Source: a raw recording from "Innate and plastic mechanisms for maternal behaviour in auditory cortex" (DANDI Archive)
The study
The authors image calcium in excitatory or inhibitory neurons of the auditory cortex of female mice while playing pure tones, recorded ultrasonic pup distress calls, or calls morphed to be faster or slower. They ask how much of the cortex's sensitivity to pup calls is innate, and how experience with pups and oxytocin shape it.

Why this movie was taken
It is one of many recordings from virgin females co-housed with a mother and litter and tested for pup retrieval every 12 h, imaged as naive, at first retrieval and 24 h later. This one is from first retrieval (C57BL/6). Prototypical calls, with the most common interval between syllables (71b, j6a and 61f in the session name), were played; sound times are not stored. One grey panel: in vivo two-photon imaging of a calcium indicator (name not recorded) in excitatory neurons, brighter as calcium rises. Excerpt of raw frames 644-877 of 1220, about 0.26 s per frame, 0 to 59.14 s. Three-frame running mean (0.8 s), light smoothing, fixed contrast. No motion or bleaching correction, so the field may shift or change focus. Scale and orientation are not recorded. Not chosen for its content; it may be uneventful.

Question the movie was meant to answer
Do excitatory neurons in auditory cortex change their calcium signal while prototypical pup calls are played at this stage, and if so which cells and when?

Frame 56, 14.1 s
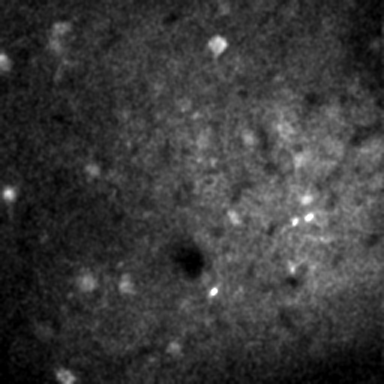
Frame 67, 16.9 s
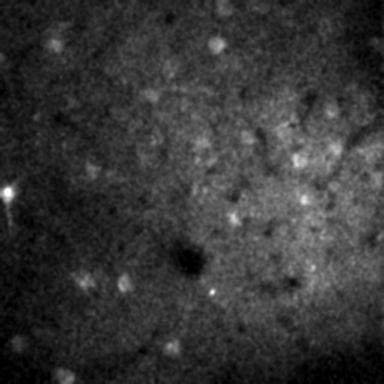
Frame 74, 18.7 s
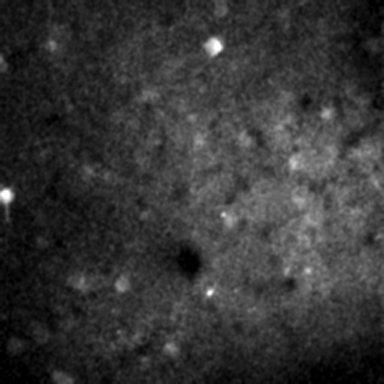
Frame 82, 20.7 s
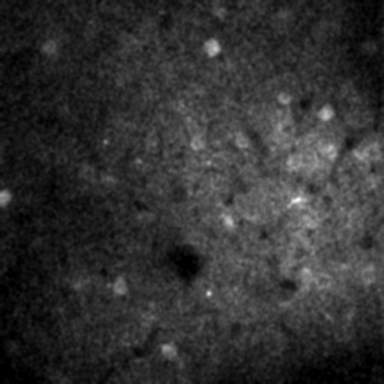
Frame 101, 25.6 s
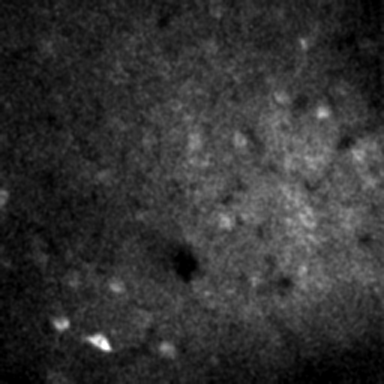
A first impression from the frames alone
The main shared neuropil rises fall roughly 10 s apart. Seen, using times already noted: broad rises near 14, 23, 33, 45 and 55 s are about 9, 10, 12 and 10 s apart. An earlier rise near 2 s would add another interval of about 12 s. The summary calls the spacing uneven because it includes 30 s. Smaller rises at 16.4 and 58.6 s and the large one at 30 s do not fit, so picking events may create the pattern. Inference: a slow rhythm could come from stimulus trial spacing, infraslow cortical or arousal fluctuations, or a behavioural cycle. Regular timing would offer a route to stimulus structure even though sound times are missing.

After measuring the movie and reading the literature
No clear ten-second rhythm in cortical background
In one minute of recording the background glow of this mouse's auditory cortex rises and falls together across the field, but four of the five listed rises are real, one is a dip, and no ten-second beat is detected, although the test was too weak to exclude a faint one.

The tests that would settle this could not be run: the full 1220-frame file, a silent recording and the sound times are all missing, and the source paper could not be opened.

Neuropil is the haze of axons and dendrites between cell bodies; its calcium signal reports the summed activity of many neurons. The first reader thought this haze brightened about every 10 s.

The haze does fluctuate as one. It spans about 0.91-1.14 of its median, nine tiles correlate at 0.80, and five of five other movies behave alike (r 0.47-0.75). Coherent neuropil is known in visual cortex (PMC5519560). Out-of-focus light may add to it: dark vessel pixels follow the signal.

The 10 s beat was not detected. Four of the five listed rises are peaks, out of twelve; the one at 23 s is a trough. Intervals are irregular (CV 0.66) and the unfiltered autocorrelation is negative near 10 s. At most three peaks follow each other at about 10 s. Whether noise easily produces five depends on the criteria: 63% of red-noise traces with loose ones, 3% with the strictest. None of the five other movies has a significant unfiltered peak; one naive mouse has a high-passed one, p=0.007 uncorrected.

Displacement explains 41% of the main trace, so part of the slow change may be movement or focus, though displacement shows no 10 s autocorrelation peak.

Evidence against my reading: a one-minute excerpt has little power, finding a 4% sine only 53% of the time, and the high-passed trace does fold best at 10.5 s, without significance.

There is one exploratory lead. Folded on absolute frame number, this movie and another of the same mouse and stage share a profile at 20 frames (r=0.93) and 40 frames (r=0.88), with p=0.007 corrected for period, or 0.033 unfiltered; their displacement does not. But this is one of fifteen pairs, about what chance allows at 0.05. The pooled test fails without the main movie (p=0.243) and in the other three mice (p=0.821). Repeats within a recording are unreliable, and cells fold in one of six movies.

What is seen: shared, irregular neuropil rises that correlate with slow displacement. What is untested: whether sound, arousal or focus causes them. Nothing new is established.

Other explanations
1. Stimulus trials on a fixed 20- or 40-frame clock (5.12 or 10.24 s); about 20%. Needed tests that cannot be run: sound times, full files, silent recording. FOR: main and other6 (same mouse and stage, pup-call playback) share a profile on absolute frame number, r=0.93 at 20 and 0.88 at 40 frames; best of periods 16-60, period-corrected p=0.007, or 0.033 unfiltered. It survives displacement regression in four filter settings (p 0.002-0.039). Displacement does not share a profile (x p=0.081 and 0.18; y p=0.514 and 0.766). Arithmetic only: 1220 = 20 + 30x40. AGAINST: only 1 of 15 pairs survives period correction, and about 1 in 15 is expected at 0.05; 0.007 is not corrected for 15 pairs. Pooled over six movies global p=0.022, but 0.243 without main and 0.821 in the other three mice; variants pooled over all six give 0.025-0.26, and without main a period of 11.25 frames often leads. Without main, p at the single periods 20 and 40 is 0.03 and 0.029, chosen after seeing main. Cycle reliability at 40 frames: 0.21 main, 0.02 other6. Cell onsets fold at 20 frames in 1 of 6 movies (other6, p=0.0045; main p=0.07). High-pass filtering can also make noise look quasi-periodic.
2. Slow displacement or focus change; about 60% that it shapes the 18 s component. FOR: 41% of variance; step-like shifts. AGAINST: frame-to-frame speed is uncorrelated with signal (0.02, -0.04) and displacement has no 10 s autocorrelation peak (-0.24, -0.39); high-passed displacement does fold in the 9-12 s band (0.32, 0.24).
3. True infraslow or arousal rhythm; about 10%. No behavioural data; 0 of 6 movies with a significant unfiltered 10 s autocorrelation.
4. Rhythm near 3 s: autocorrelation 0.41 main, 0.33 other6; spectral p=0.058 and 0.051, becoming 0.0085 and 0.33 after displacement regression. Not established.
5. Out-of-focus light: possible; dark vessel pixels follow the signal (r=0.76, slope 0.26).

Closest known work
Nearest opened: PMC5519560 (passages). Two-photon neuropil in mouse V1 is coherent over at least 200 um, more than cells are, and depends on brain state. Same: coherent neuropil. Differs: visual cortex; no 10 s beat in the passages read. Left as new: nothing established; only an untested clock-locked hint in one pair of recordings. PMC10238096 (opened, passages): cholinergic and noradrenergic axons share a slow behavioural-state signal, coherent with walking speed at about 0.1 Hz. Differs: axons, with behaviour measured. PMC6198276 (opened, passages): review of 0.01-0.1 Hz rhythms; 10 s is the upper edge. PMC6968873 (opened, passages): spontaneous two-photon activity in mouse auditory cortex; neuropil treated as contamination. PMC8387235 (opened, no match to terms). PMC13321355 (opened, passages): pup-call playback and c-Fos; no imaging interval seen. PMC8971709 (opened, passages): commentary citing Schiavo 2020; no imaging protocol seen.

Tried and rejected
Unfiltered autocorrelation and spectrum near 10 s: nothing. Chain counting: real trace 3; the red-noise rate of five or more ranges from 3 to 63% with criteria. High-pass folding: 10.5 s, global p=0.225. Displacement as source of a 10 s beat: no autocorrelation peak. Cell onsets on a 20-frame clock: 1 of 6 movies. Rasters at 40 frames: no obvious locked response by eye. All 15 movie pairs on the clock: 1 survives period correction. Not runnable: full 1220 frames, silent control, sound times.

